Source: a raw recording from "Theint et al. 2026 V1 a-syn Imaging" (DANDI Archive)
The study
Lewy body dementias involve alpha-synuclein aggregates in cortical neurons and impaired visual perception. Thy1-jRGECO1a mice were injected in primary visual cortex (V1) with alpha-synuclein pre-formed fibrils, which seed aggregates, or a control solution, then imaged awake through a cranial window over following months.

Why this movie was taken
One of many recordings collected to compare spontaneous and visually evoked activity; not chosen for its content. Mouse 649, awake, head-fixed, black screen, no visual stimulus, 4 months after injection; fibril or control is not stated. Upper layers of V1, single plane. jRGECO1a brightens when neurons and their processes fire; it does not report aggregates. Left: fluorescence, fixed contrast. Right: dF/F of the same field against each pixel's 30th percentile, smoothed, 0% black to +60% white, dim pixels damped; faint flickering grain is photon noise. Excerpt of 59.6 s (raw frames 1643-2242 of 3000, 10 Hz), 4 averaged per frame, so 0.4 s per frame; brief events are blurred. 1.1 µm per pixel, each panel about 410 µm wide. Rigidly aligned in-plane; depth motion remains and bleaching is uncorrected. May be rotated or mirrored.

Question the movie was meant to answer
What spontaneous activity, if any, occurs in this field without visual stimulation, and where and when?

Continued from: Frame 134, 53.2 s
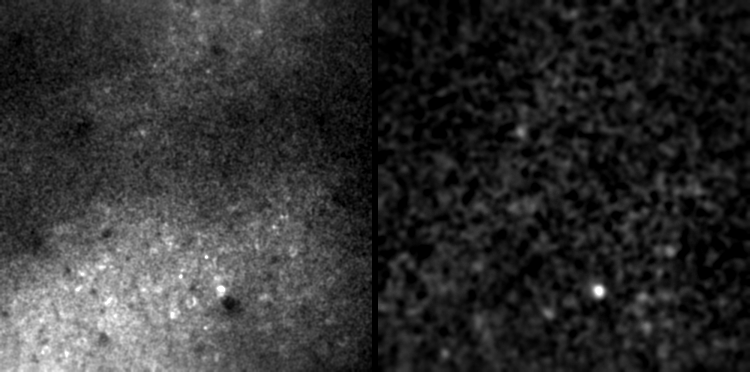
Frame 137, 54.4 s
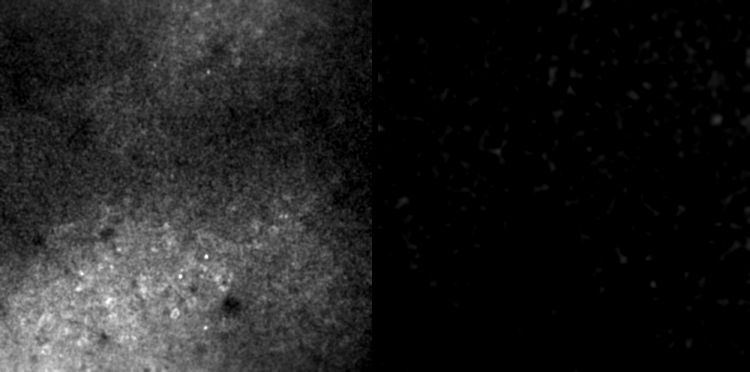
The neuron bordering the large dark gap holds its strong calcium signal and then clears it, as a small local group fires briefly elsewhere. Its soma still saturates dF/F at 53.6 s, is weak at 54.0 s and is lost at 54.4 s. The plateau from 53.2 to 53.6 s suggests spiking continued for several hundred milliseconds; the fall afterwards is as fast as the indicator allows, which points to an abrupt end.

At 53.6 s two or three adjoining somata or processes deep in the bright region light up across about 40 µm, in fluorescence too, while tissue around them barely changes. Shared local input is plausible; only one remains weakly raised at 54.0 s. A cell about 70 µm beyond the burster is raised at 53.6 s only. The ring-shaped soma rises modestly at 54.0 s despite a falling background, which favours weak firing or sharper focus.

By 54.4 s fluorescence is about 8% below its usual level through nearly the whole field. The small bright points keep their brightness, so a shared fall in neuropil calcium is more likely than depth motion. The ring-shaped soma fades while a neighbour's ring about 20 µm away stays visible, so a slight focus change may accompany it.

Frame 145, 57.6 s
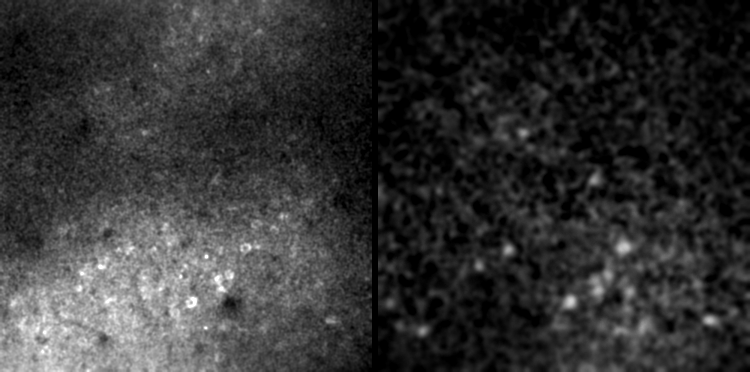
Firing passes between single cells, then a loose group of neurons around the large dark gap brightens together. A soma far beyond the gap is raised at 54.8 s, four separated sites at 55.6 s, and at 56.0 s, largely alone, the soma bordering the gap that fired at 53.2 s. Each is lost within a frame or so, consistent with brief bursts. At 56.4 s fluorescence falls about 5% below its usual level in the lower, brighter field but not in the upper one, so any loss of neuropil drive is regional.

At 57.2 s the ring-shaped soma and a cell about 85 µm away rise weakly, and both strengthen at 57.6 s. Two or three cells between them join, including both neurons that fired together at 16.4 s, along with the far soma and a few scattered spots. Shared input is plausible and real firing likely, because the two leading cells build up over two frames with a dark, vessel-like curve visible in both. The lower neuropil lifts by about 6% as they fire, as common drive would cause, though sharper rings suggest that refocusing may enlarge the apparent group. Most of the upper field stays near baseline, so recruitment is local.

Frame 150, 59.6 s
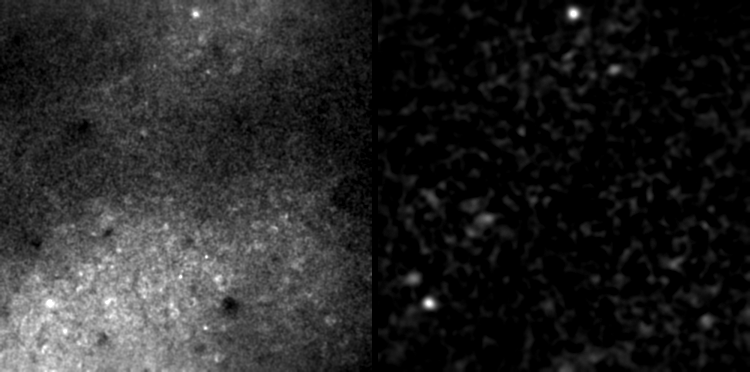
The loose group around the large dark gap comes apart, leaving the ring-shaped neuron to fire a strong burst alone. At 58.0 s its soma saturates dF/F, with only a faint adjoining spot, while its partner 85 µm away is lost. It stays equally bright at 58.4 s and is weak by 58.8 s. With an indicator half-decay of 0.11 to 0.18 s [PMC6181368], that plateau means prolonged spiking. The group may have shared an input at 57.6 s that only this cell sustained.

At 59.2 s about seven separated sites light up, including a soma about 25 µm from the ring. By 59.6 s most are weak or lost as field fluorescence slips a few percent. Yet one cell in the dim upper tissue strengthens and another deep in the bright region, roughly 355 µm away, stays bright, so both are probably firing. Both have fired before, at 37.2 s and at 8.8 s among other times.

Overall, strong bursts are sparse and shifting, with several cells firing repeatedly and one deep pair bursting together more than once. Beneath them the whole neuropil rises and falls, and more cells are active when it is high, so the network shares a common drive even though no single event recruits most cells. Depth motion may still hide some firing.

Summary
In awake V1, ongoing cortical and thalamic input makes excitatory neurons spike without a visual stimulus. Calcium enters with each burst, brightens jRGECO1a in the soma, and is then cleared. Here the network starts nearly quiet (0.0 s), then scattered neurons fire in turn, several of them repeatedly. The ring-shaped cell beside the large dark gap bursts at 8.4, 42.4, 50.4 and 58.0 s, and another bordering it at 16.4, 17.2, 19.2, 21.6 and 53.2 s. Deep in the bright region one neuron bursts at 12.8, 40.8 and 49.2 s, with a neighbour about 55 µm away rising each time. One neuron stays raised from 31.6 to 33.2 s; as half of this indicator's signal is lost within 0.11 to 0.18 s [PMC6181368], this means prolonged spiking. Fluorescence of the whole field also rises and falls by several percent (low at 13.6, 18.0, 24.4, 36.0 and 54.4 s; high at 22.0, 24.8, 30.8 and 41.2 s). Small bright points do not dim in the troughs, so shared neuropil calcium explains them better than depth motion or changing illumination.

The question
The movie answers the question largely. Spontaneous activity is clearly present at two levels. Brief bursts occur in single, separated somata, usually lasting one to a few frames, through the bright region, around the dark gap and, less often, in the dim upper tissue; the clearest are at 8.4, 12.8, 19.2, 35.2, 37.2, 40.8, 42.4, 49.2, 53.2 and 58.0 s. Beneath them a field-wide fluctuation links the cells: about 1.5 somata stand out from their surroundings when the field is more than 5% low, against 6 when it is more than 4% high. In a grating recording from the same mouse two months later, field fluorescence follows the 4 s stimulus cycle, so this signal can report network drive. No event recruits most cells, and no wave was identified. Exact cell counts remain uncertain, because small depth shifts hide or reveal cells and low signal limits the dim tissue. One excerpt with unstated treatment cannot show whether fibrils alter this activity.

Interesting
1. Two neurons about 55 µm apart deep in the bright region burst together at 40.8 and 49.2 s, and weakly at 12.8 s. Their traces correlate (0.39) more than in any time-shifted comparison, although the pair was picked after seeing it. Shared input or a synapse could explain it. Longer recordings and paired optical stimulation would test it.

2. Small bright points near the gap persist from 0.0 to 59.6 s without matching dF/F transients or field-wide drops. They could be indicator accumulated in lysosomes, as reported for Thy1-jRGECO1a mice [PMC6181368], or autofluorescent material. Their persistence is clear, their identity a guess. Spectral imaging and post-mortem LAMP1 and phospho-synuclein staining could identify them.

3. The field-wide fluctuation and the number of active cells rise together (correlation 0.50, gone within about a second). Neuropil in V1 is known to fluctuate coherently over at least 200 µm [PMC5519560]. Arousal or movement may set its level, but nothing here reports either, and movement could contribute to the fastest changes. Simultaneous running, pupil and depth tracking would test it.

